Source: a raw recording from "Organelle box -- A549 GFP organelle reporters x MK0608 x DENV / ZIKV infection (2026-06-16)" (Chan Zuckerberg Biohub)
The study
Live A549 human lung adenocarcinoma cells, each well with one GFP organelle marker (SEC61B, TOMM20 or G3BP1) and one mCherry virus reporter, are filmed with or without dengue or Zika virus, in MK-0608 (an inhibitor of viral genome replication) or its solvent DMSO.

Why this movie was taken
It is one of 16 fields of the Zika virus plus DMSO condition; the other G3BP1 wells are uninfected with DMSO, uninfected with MK-0608, and Zika with MK-0608. Fields may overlap and are not independent replicates. Top left: GFP-G3BP1, a stress granule marker (maximum projection, perhaps not the full cell depth). Top right: label-free phase, one plane. Bottom left: mCherry pAL17, a Zika translocation sensor; from general knowledge, such sensors are anchored in the endoplasmic reticulum and built to move to the nucleus when cut by viral protease. Bottom right: merge, GFP green, mCherry magenta. Four frames at 0, 6, 12 and 18 h; filming began a few hours after virus was added, dose not given. 0.353 µm per pixel; fixed contrast, gamma 0.7, bright parts can saturate; no bleaching, drift or focus correction. Cells cannot be reliably followed across 6 h gaps.

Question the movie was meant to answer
Do the distributions of G3BP1 and the sensor change over 18 h in virus-exposed cells without the drug, and if so when and in which cells?

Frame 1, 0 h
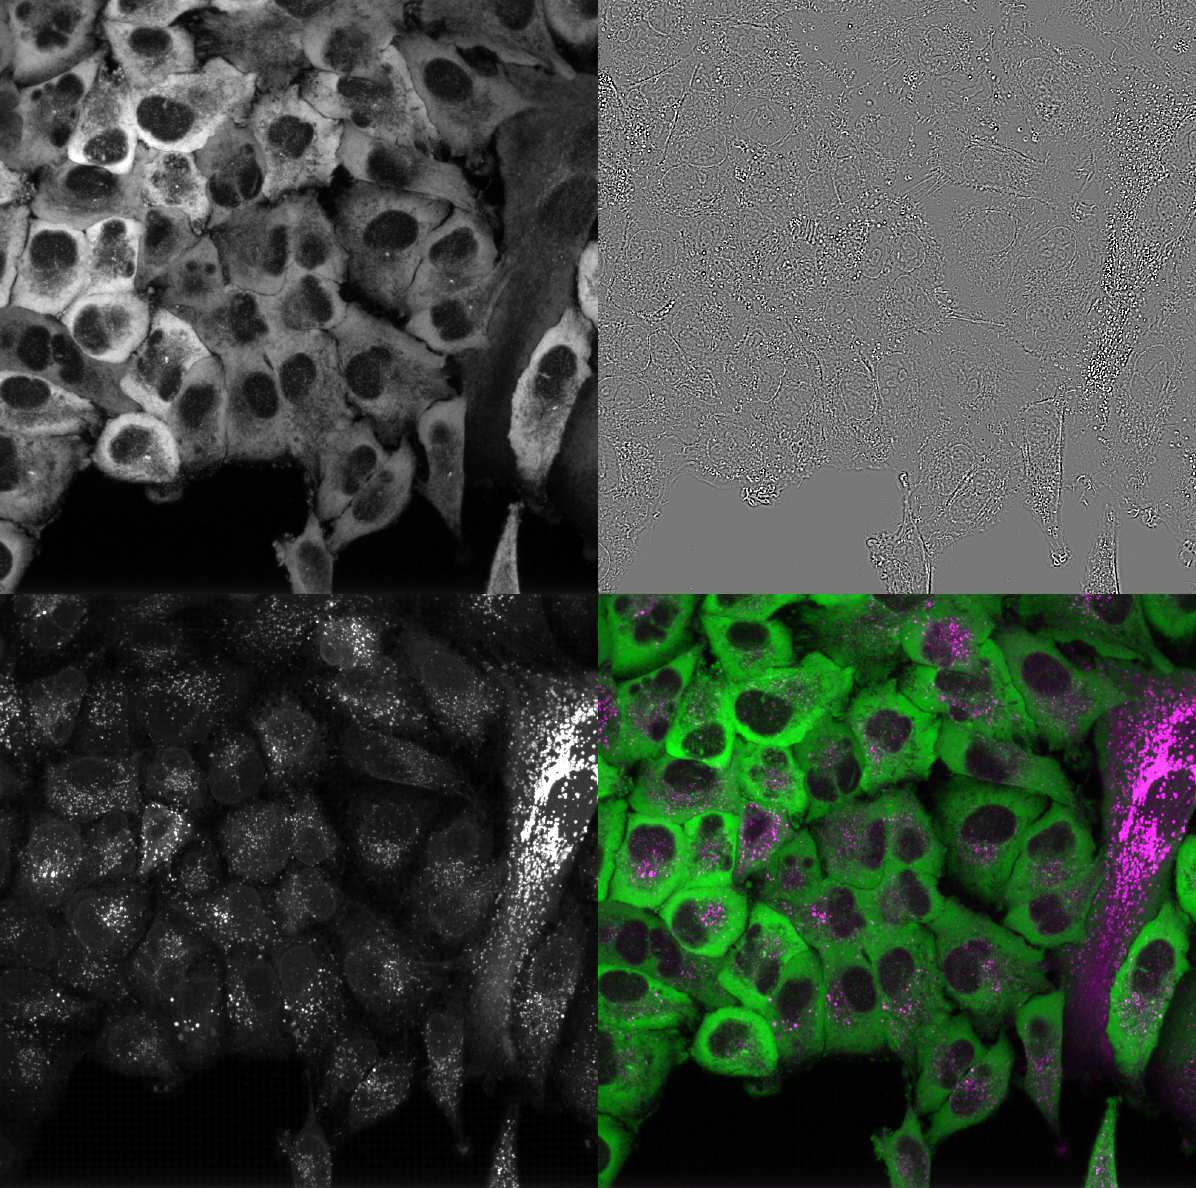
These A549 cells are an epithelial sheet with a free edge, exposed to Zika a few hours ago, with only DMSO present, so replication is not blocked. Zika's RNA is translated and copied on ER membranes, where its NS2B-NS3 protease cuts the viral polyprotein. If the sensor works as such reporters generally do, that protease should also free mCherry from the ER to enter the nucleus. G3BP1 reports a different response: when stress halts translation, it condenses with stalled mRNAs into stress granules. In other studies Zika often suppresses these granules, so their absence would not rule out infection.

At this point neither response is evident. G3BP1 is spread through the cytoplasm and left out of the nuclei, with only a few tiny bright specks in a few cells, and its level varies from cell to cell, probably through uneven expression. The sensor sits mostly in cytoplasmic puncta, often clustered beside the nucleus, and most nuclei stay dim. The puncta do not look like a continuous ER network; some may be lysosomes, where mCherry resists degradation. One very large, spread cell carries far more sensor and little G3BP1, probably a pre-existing expression difference rather than infection.

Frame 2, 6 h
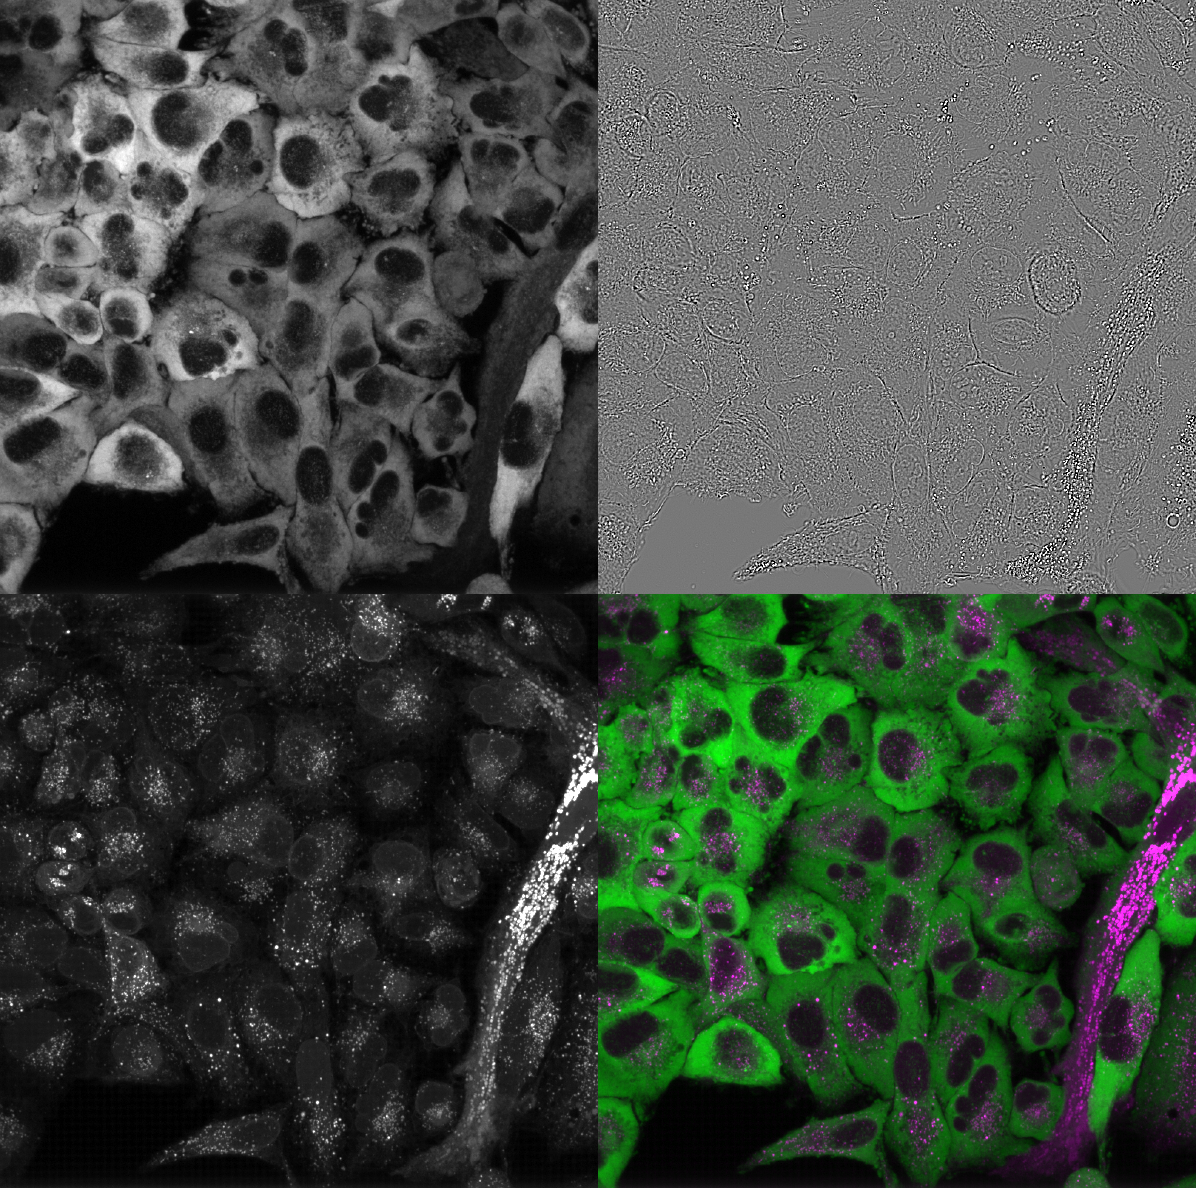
The cells are still growing and moving, and neither reporter shows a clear response to virus. G3BP1 stays spread through the cytoplasm. One cell has a few bright specks, but such specks are no commoner than in uninfected fields and do not amount to a granule response; the G3BP1-free bodies near its nucleus are probably small nuclear lobes or micronuclei, since the clearest is rimmed by sensor like the nucleus itself. The sensor remains in cytoplasmic puncta and most nuclei stay dim, while the faint haze and rims around nuclei, already present at 0 h, fit an uncut, ER-anchored pool. Infection may be absent, or too early for enough viral protease; a comparable ER-anchored reporter began entering nuclei about 8 h after dengue infection [PMC9640912].

The sheet has become more crowded and some cells have spread into the open space. Small, rounded neighbours with tightly clustered puncta are probably recent daughters, and one rounded cell whose G3BP1 no longer leaves a dark nucleus is probably in mitosis. The large sensor-rich cell has narrowed into a strip, packing its puncta together, probably by retracting or being squeezed; its nucleus stays darker than the puncta.

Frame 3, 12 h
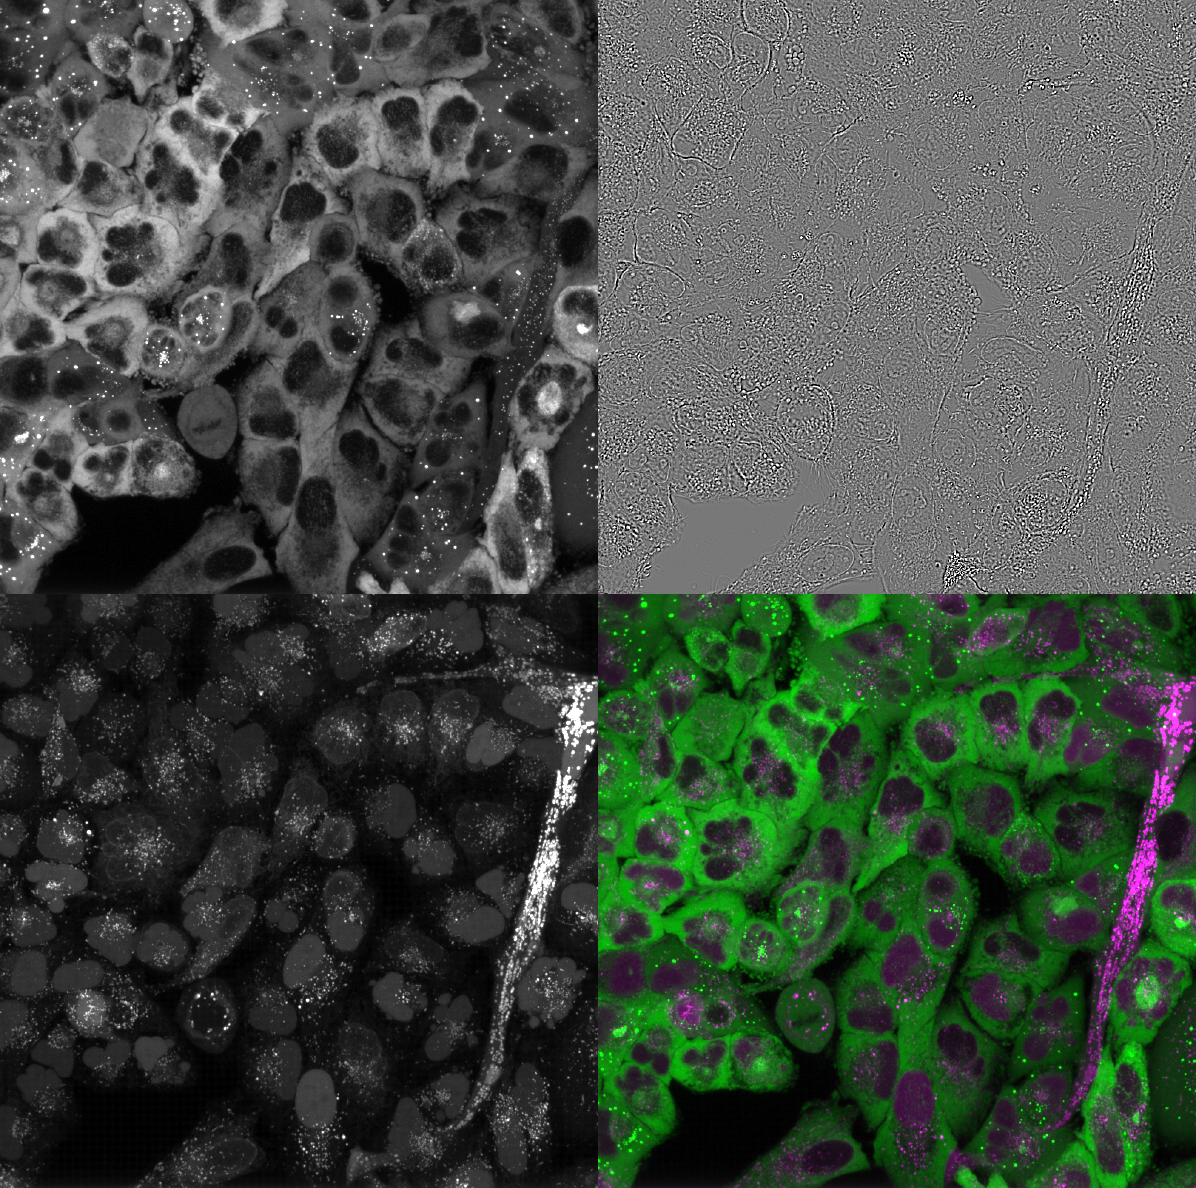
Viral protease has probably become active in much of the sheet since 6 h. The sensor now fills many nuclei with an even haze, and about half of the nuclei measured hold at least twice the sensor of their surroundings, against roughly one in eight before. The faint haze and nuclear rims have faded around filled nuclei while puncta remain, as expected if mCherry is cut from its ER anchor and imported. Nuclear levels differ between neighbours, probably because infection is not synchronous.

G3BP1 has also condensed into many small, round granules in a subset of cells, covering roughly a third of the sheet. They may be stress granules holding stalled mRNAs, but A549 cells sensing double-stranded RNA can instead form small, round G3BP1 bodies when RNase L degrades mRNA [PMC7008361]; G3BP1 alone cannot separate these. The large sensor-rich cell now has both a filled nucleus and fine granules. Other cells with strongly sensor-positive nuclei keep diffuse G3BP1, so the responses are not tightly coupled. A few cells gather G3BP1 beside or between nuclear lobes, where Zika's replication compartment often dents the nucleus in other cells [PMC8699624]. Lobed nuclei occur without virus, so shape alone is weak evidence.

One rounded cell, its chromosomes excluding G3BP1 as a metaphase plate, shows that division continues. Sampled uninfected fields show neither change at this time, and Zika fields with MK-0608 show little of either, which points to viral replication.

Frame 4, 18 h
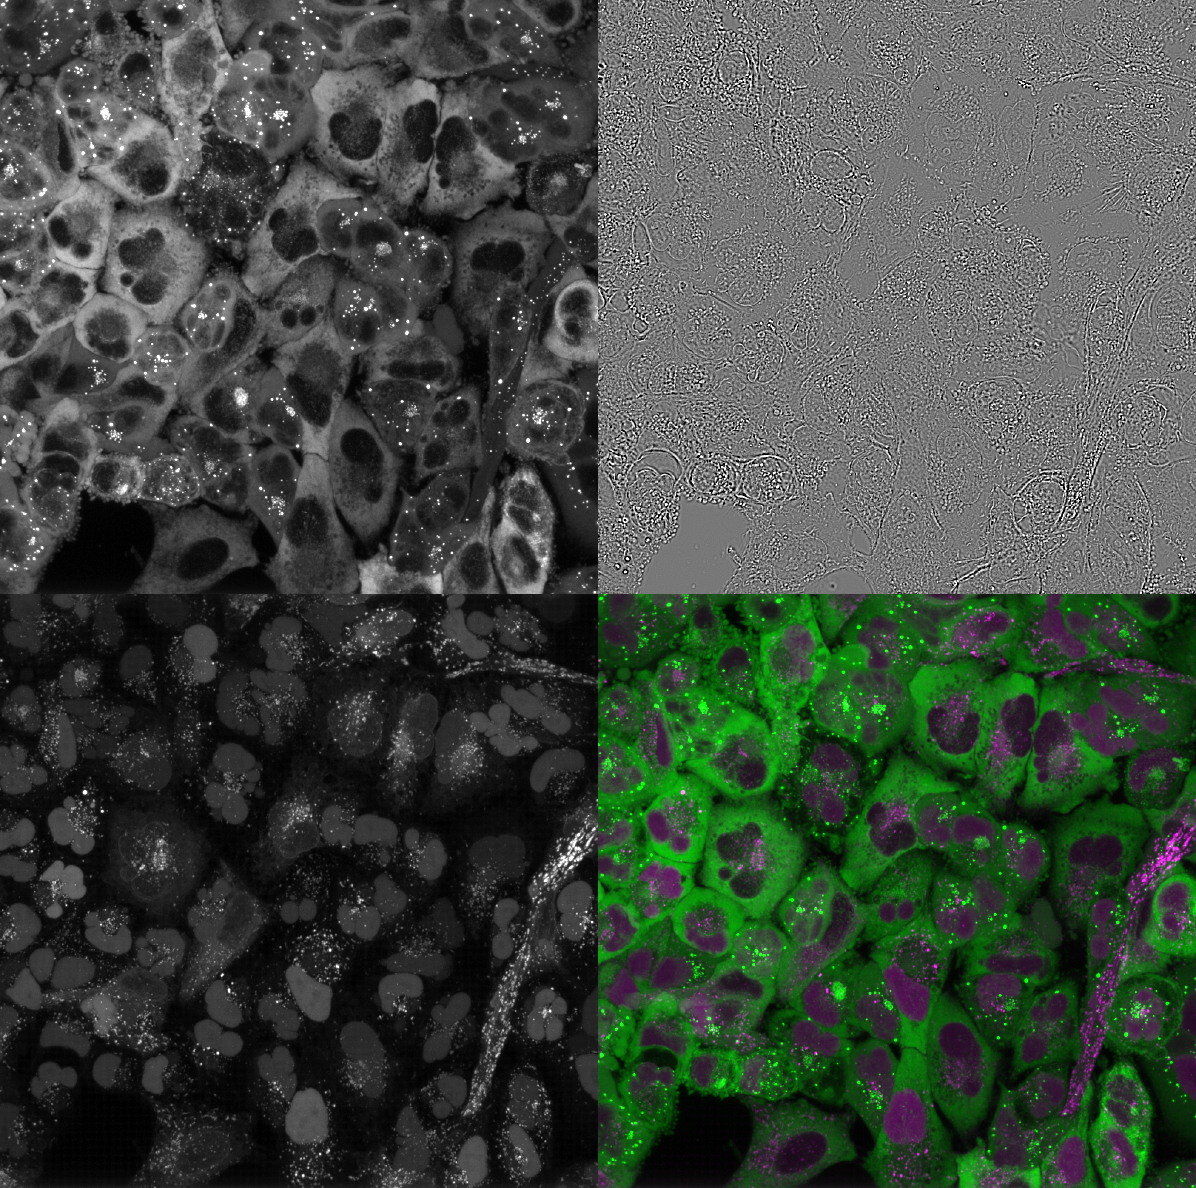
The response has spread through the sheet since 12 h. More nuclei hold a distinct, even sensor haze, many are somewhat brighter, and the faint cytoplasmic haze has thinned further, so cut mCherry is probably still accumulating at the expense of the ER-anchored pool. Neighbours still differ: several large cells with diffuse G3BP1 keep fairly dim nuclei and a visible cytoplasmic haze, and may be at an earlier stage, or uninfected.

More cells now carry G3BP1 granules, which occupy roughly half of the sheet. Scattered granules have not clearly enlarged, with a typical apparent diameter near 0.6 µm at both times, close to what the image can resolve; instead they are more numerous, and large clusters beside nuclei or between their lobes have about doubled. Stress granules or RNase L bodies drawn together would fit, as would G3BP1 held at replication sites. Average G3BP1 signal per cell area has fallen by about a tenth while uninfected cells stay nearly level, so protein synthesis may be failing, through translation arrest or mRNA loss. One cell has many small granules in an almost dark cytoplasm, perhaps because they drew down its diffuse pool. The two responses remain uncoupled: near the free edge, a cell with one of the brightest nuclei still has diffuse G3BP1, as a similarly placed cell did at 12 h.

Most cells remain attached, so widespread death is not evident. Sampled uninfected fields still lack both changes; with MK-0608, Zika-exposed fields now show filled nuclei and a few granule-bearing cells, so the drug appears to delay or weaken the response rather than abolish it.

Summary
Zika makes its proteins on ER membranes. Its protease should also cut an ER-anchored sensor, freeing mCherry to enter the nucleus. G3BP1 reports another branch of the response, condensing with RNA when translation is blocked or when antiviral RNase L degrades mRNA.

At 0 and 6 h the A549 cells grew, moved and filled open space. G3BP1 stayed diffuse apart from rare specks, and the sensor was mainly in cytoplasmic puncta outside dim nuclei. By 12 h mCherry filled many nuclei while the faint cytoplasmic haze faded, probably because viral protease had cut the sensor, and G3BP1 had formed granules in a subset of cells. One cell was in metaphase, so division had not stopped everywhere.

By 18 h more nuclei were distinctly filled, many of them somewhat more brightly, and more cells carried scattered or clustered granules, while average G3BP1 signal slipped by about a tenth. Cells still differed, probably through different times of infection or different viral loads. Most remained attached, so the response came before any widespread death.

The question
Yes, both distributions change. Neither shows a clear response at 0 or 6 h; both have changed at 12 h and spread further at 18 h, so clear onset falls between 6 and 12 h of filming. Nuclear sensor appears in much of the sheet, G3BP1 granules in roughly a third of its area at 12 h and half at 18 h. Many granule-bearing cells have sensor-filled nuclei, but some sensor-positive cells keep diffuse G3BP1, and several large diffuse-G3BP1 cells keep dim nuclei.

Six-hour gaps hide which response came first in any cell, and this movie alone cannot assign the cause. The comparison wells help: two uninfected fields (one with DMSO, one with MK-0608) show neither change through 18 h, a second Zika plus DMSO field repeats both, and two Zika fields with MK-0608 show little at 12 h, then filled nuclei and only a few granule-bearing cells at 18 h. This supports a replication-driven response that the drug delays or weakens, though each condition is a single well.

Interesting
1. The two responses look linked in one direction: granules often accompany a sensor-filled nucleus, but such a nucleus does not guarantee granules. Granules may need a later stage or more double-stranded RNA, or Zika may suppress them in some cells. Confidence is moderate. Imaging every 15–30 min and staining for phosphorylated eIF2α and viral RNA would test this.

2. The granules may not all be stress granules. In A549 cells with active RNase L, transfected double-stranded RNA yields small, round RNase L-dependent G3BP1 bodies instead [PMC7008361], yet stress granules with phosphorylated eIF2α were reported in about 10% of Zika-infected A549 cells [PMC10830107]. The clusters beside nuclei could also be G3BP1 at replication sites: one study found G3BP1 with Zika double-stranded RNA [PMC6613768], another found no enrichment at replication organelles [PMC10830107]. The clustering is clear, its cause uncertain. Emetine, which blocks double-stranded-RNA-induced stress granules but spares RNase L bodies [PMC7008361], RNase L-knockout cells, and staining for double-stranded RNA and NS3 would help separate them.

3. Sensor puncta persist even in cells with filled nuclei, while the faint cytoplasmic haze and nuclear rims fade. The haze is probably the cleavable ER pool; part of the puncta may sit in lysosomes, beyond the protease's reach. Nuclear gain and haze loss would then be better readouts than puncta. Confidence is low to moderate. A lysosome dye and a protease-resistant sensor would test this.

